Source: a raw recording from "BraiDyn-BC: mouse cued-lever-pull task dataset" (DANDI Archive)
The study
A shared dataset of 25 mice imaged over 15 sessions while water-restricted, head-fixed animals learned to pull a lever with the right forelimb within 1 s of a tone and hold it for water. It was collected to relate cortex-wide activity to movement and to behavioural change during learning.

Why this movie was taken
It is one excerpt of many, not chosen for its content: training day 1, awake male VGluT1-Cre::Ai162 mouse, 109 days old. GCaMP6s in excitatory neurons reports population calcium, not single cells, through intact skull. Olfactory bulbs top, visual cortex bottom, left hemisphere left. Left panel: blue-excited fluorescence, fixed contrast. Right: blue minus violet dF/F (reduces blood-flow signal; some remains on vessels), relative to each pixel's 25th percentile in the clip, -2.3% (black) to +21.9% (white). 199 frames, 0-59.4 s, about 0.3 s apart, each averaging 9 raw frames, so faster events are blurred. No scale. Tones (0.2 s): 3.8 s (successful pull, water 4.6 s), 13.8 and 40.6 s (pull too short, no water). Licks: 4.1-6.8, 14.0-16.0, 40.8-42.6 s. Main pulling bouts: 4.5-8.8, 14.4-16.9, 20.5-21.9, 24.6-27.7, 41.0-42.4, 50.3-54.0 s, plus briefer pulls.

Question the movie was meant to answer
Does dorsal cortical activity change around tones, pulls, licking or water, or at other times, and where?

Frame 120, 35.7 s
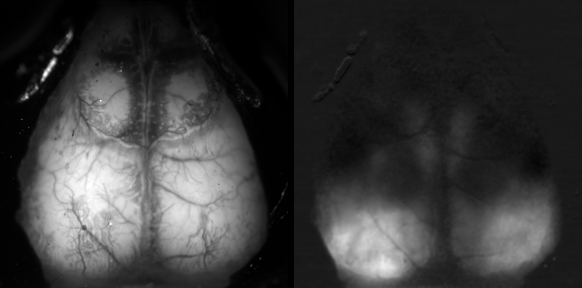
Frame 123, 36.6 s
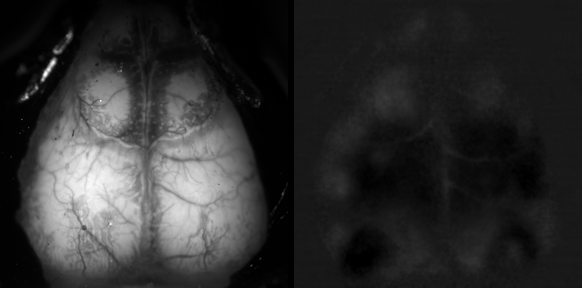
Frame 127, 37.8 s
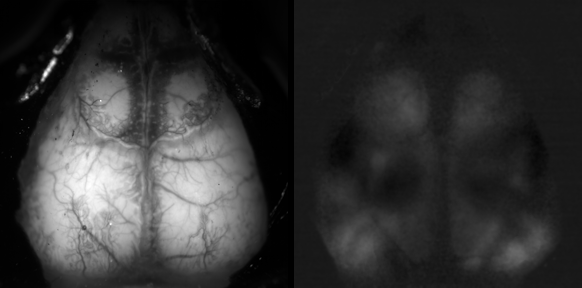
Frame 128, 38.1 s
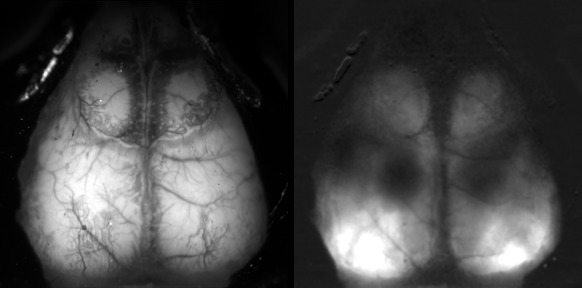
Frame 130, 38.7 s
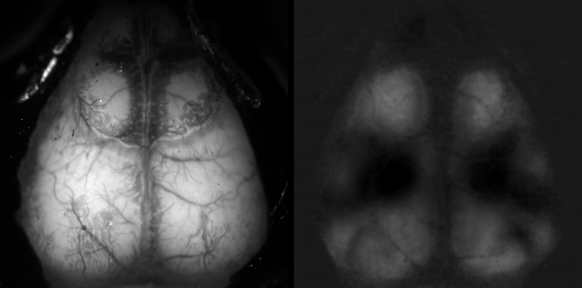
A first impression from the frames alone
A non-brain reflection changes in the same frames as the visual bursts. Seen: in the dF/F panel the streak beside the left frontal cortex is absent or barely visible at 35.4 s, appears as a dark line at 35.7 s, and is gone at 36.6 s. It is absent at 37.8 s, dark at 38.1 s, and gone or nearly gone at 38.7 s. It also appears at 3.9, 9.3, 9.9 and 59.4 s, all visual-burst frames, and in several movement frames (6.6, 14.4, 27.0, 41.1, 42.3, 54.3, 55.8 s). The fixture contains no neurons. Inference: something physical changes as the bursts begin. It could be a small head or brain shift, an unlisted change in light that would itself drive visual cortex, or cortical fluorescence scattered onto the fixture, although scatter alone would be expected to brighten it. The notes did not use this cue. It weakens 'untriggered burst in a still mouse', because 2 s load-sensor averages could miss a brief twitch or blink. It does not make the bursts artefacts, since they are areal and spare central cortex.

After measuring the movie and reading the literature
Brain activity probably fools the movie's alignment step
A bright streak beside the brain seems to change during visual-cortex bursts, most likely because the software that removes head motion mistakes uneven brightening of the brain for movement and slides the whole picture by about a tenth of a pixel.

Visual cortex of both hemispheres flares in brief bursts in this awake mouse. The first reader saw a streak on the head fixture, which has no neurons, change in the same frames and inferred a physical event at burst onset.

What cannot be tested comes first: unregistered frames, the authors' shift vectors and full-rate behaviour are not available, so the cause is inferred.

The streak does change, as paired bright and dark edges whose polarity reverses between visual-burst and movement frames. That is displacement, not dimming. At 35.7 s fixture and cortex shift up together by 0.08-0.11 px before calibration; the estimator overstates shifts 1.2-fold. Five of six strong visual-dominant peaks carry an upward shift of 0.07-0.11 px; the sixth, at 4.5 s, only 0.02. Streak brightness hardly changes.

Why would the picture move after motion correction? The authors aligned the calcium-sensitive blue frames to their own average and applied the same shift to both colours. I built images that cannot move, one static picture times each frame's smooth brightness, and aligned them by plain cross-correlation. False shifts appeared that follow the observed ones (r=0.80; time-shifted null at most 0.19), and high-passing abolished them. The sign agrees in 13 of 13 shift events here and 110 of 113 across six movies. Bright posterior cortex sends the picture up; when anterior cortex joins, the shift disappears or reverses.

All five other movies show the relation (simulation r=0.76-0.95), two of them anaesthetised, where twitching is unlikely. One exception is that in rec_16131005 the most anterior-dominant frames lack the downward shift (0 of 10).

The fit is imperfect. Twenty-five of 113 events are predicted weakly or with the wrong sign, two of them in this movie (14.7 and 33.3 s), and in rec_16130816 20 of 56 frames with a sizeable predicted shift show none. Rounding in the alignment, or small real movements tipping it, may be responsible; neither is tested. Load weakly predicts downward shifts (Spearman 0.40), not upward ones (-0.13).

Our gamma and 8-bit encoding does not create the shift. Undoing it leaves the bursts within about 0.2 percentage points. I found no measurable vessel artefact in the dF/F panel, so the visible consequence is confined to the high-contrast fixture.

The streak is therefore not evidence of a twitch, blink or light change, and does not weaken the still-mouse description; nor does it prove stillness. Activity-biased motion estimates are known from fMRI, and high-pass filtering before alignment is established in one-photon imaging. About 90% likely a processing artefact, useful as a caution.

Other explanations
(a) Real head or brain twitch as the main cause (about 5%). For: animals move at some bursts; load weakly predicts downward shift (Spearman 0.40, p=0.026); the poorly predicted shift at 33.3 s follows a pull at 32.9 s. Against: accurate registration would remove a common shift; burst-frame load bins are 0.2-1.3 and load does not predict upward shift (-0.13, p=0.49, 2 s bins only); it occurs under anaesthesia; motionless images predict the sign in 13 of 13 main-movie events.
(b) Unlisted light change as the cause of the streak signal (about 1%). Against: displacement edges with reversing polarity, streak and corner intensity nearly constant. A visible stimulus that leaves the camera signal unchanged is untested.
(c) Cortical light scattered onto the fixture (under 1%). Against: would brighten it, and could not shift fixture and brain together.
(d) Sub-step real motion tipping a rounded estimate, as a contributor to some events (about 20%). It could account for some of the 25 weakly or wrongly predicted events; untested without raw frames.
(e) Our excerpting, averaging or encoding (under 1%). Motionless images passed through the same gamma and 8 bits give 0.0015 px or less in the 9 frames tried. Averaging 9 frames can only blur shifts present in the raw frames (inference). The 25th-percentile baseline makes displaced edges visible in dF/F, but the shift is measured in the left panel.

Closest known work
Nearest: PMC12247554 (opened in passages). Resting-state global activity biases fMRI motion estimates along axes set by the signal's anterior-posterior and superior-inferior asymmetry; it cites Freire & Mangin 2001 and Freire et al. 2002 for task-evoked bias. Same principle; differs in modality. What is left here is only a case in one wide-field calcium dataset (6 excerpts, 4 mice).
PMC9265215 (opened in passages): high-pass filters one-photon frames before registration, cites NoRMCorre for this, and notes that population activity alters frame-template matching; no signed areal bias shown.
PMC5754453 (opened in passages): intensity changes disturb motion detection in cardiomyocyte calcium videos.
PMC4754735, PMC6305597: opened in passages; calcium motion-correction methods, no such bias found there.
Not opened: PMC9518861, motion-induced fluorescence artefacts (the converse problem).

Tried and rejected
Light change on streak or background: no matching intensity change. Streak moving separately from brain: rejected. Burst produced by the shift: rejected. Load as driver of upward shifts: not supported in 2 s bins. Vessel-edge artefacts in the dF/F panel: not detected; correlation with vessel gradients is 0.056 and 0.068 in shifted frames 33 and 128, 0.001 in 142, and 0.051 in unshifted frame 119, so my draft's mention of vessel artefacts is dropped. A clean 0.1 px lattice in every movie: not established. Horizontal shifts: small and poorly predicted, r 0.03-0.63. Positive controls: injected shifts recovered by the edge estimator at a constant 1.2x and exactly by cross-correlation; motionless images read 0.001 px or less.

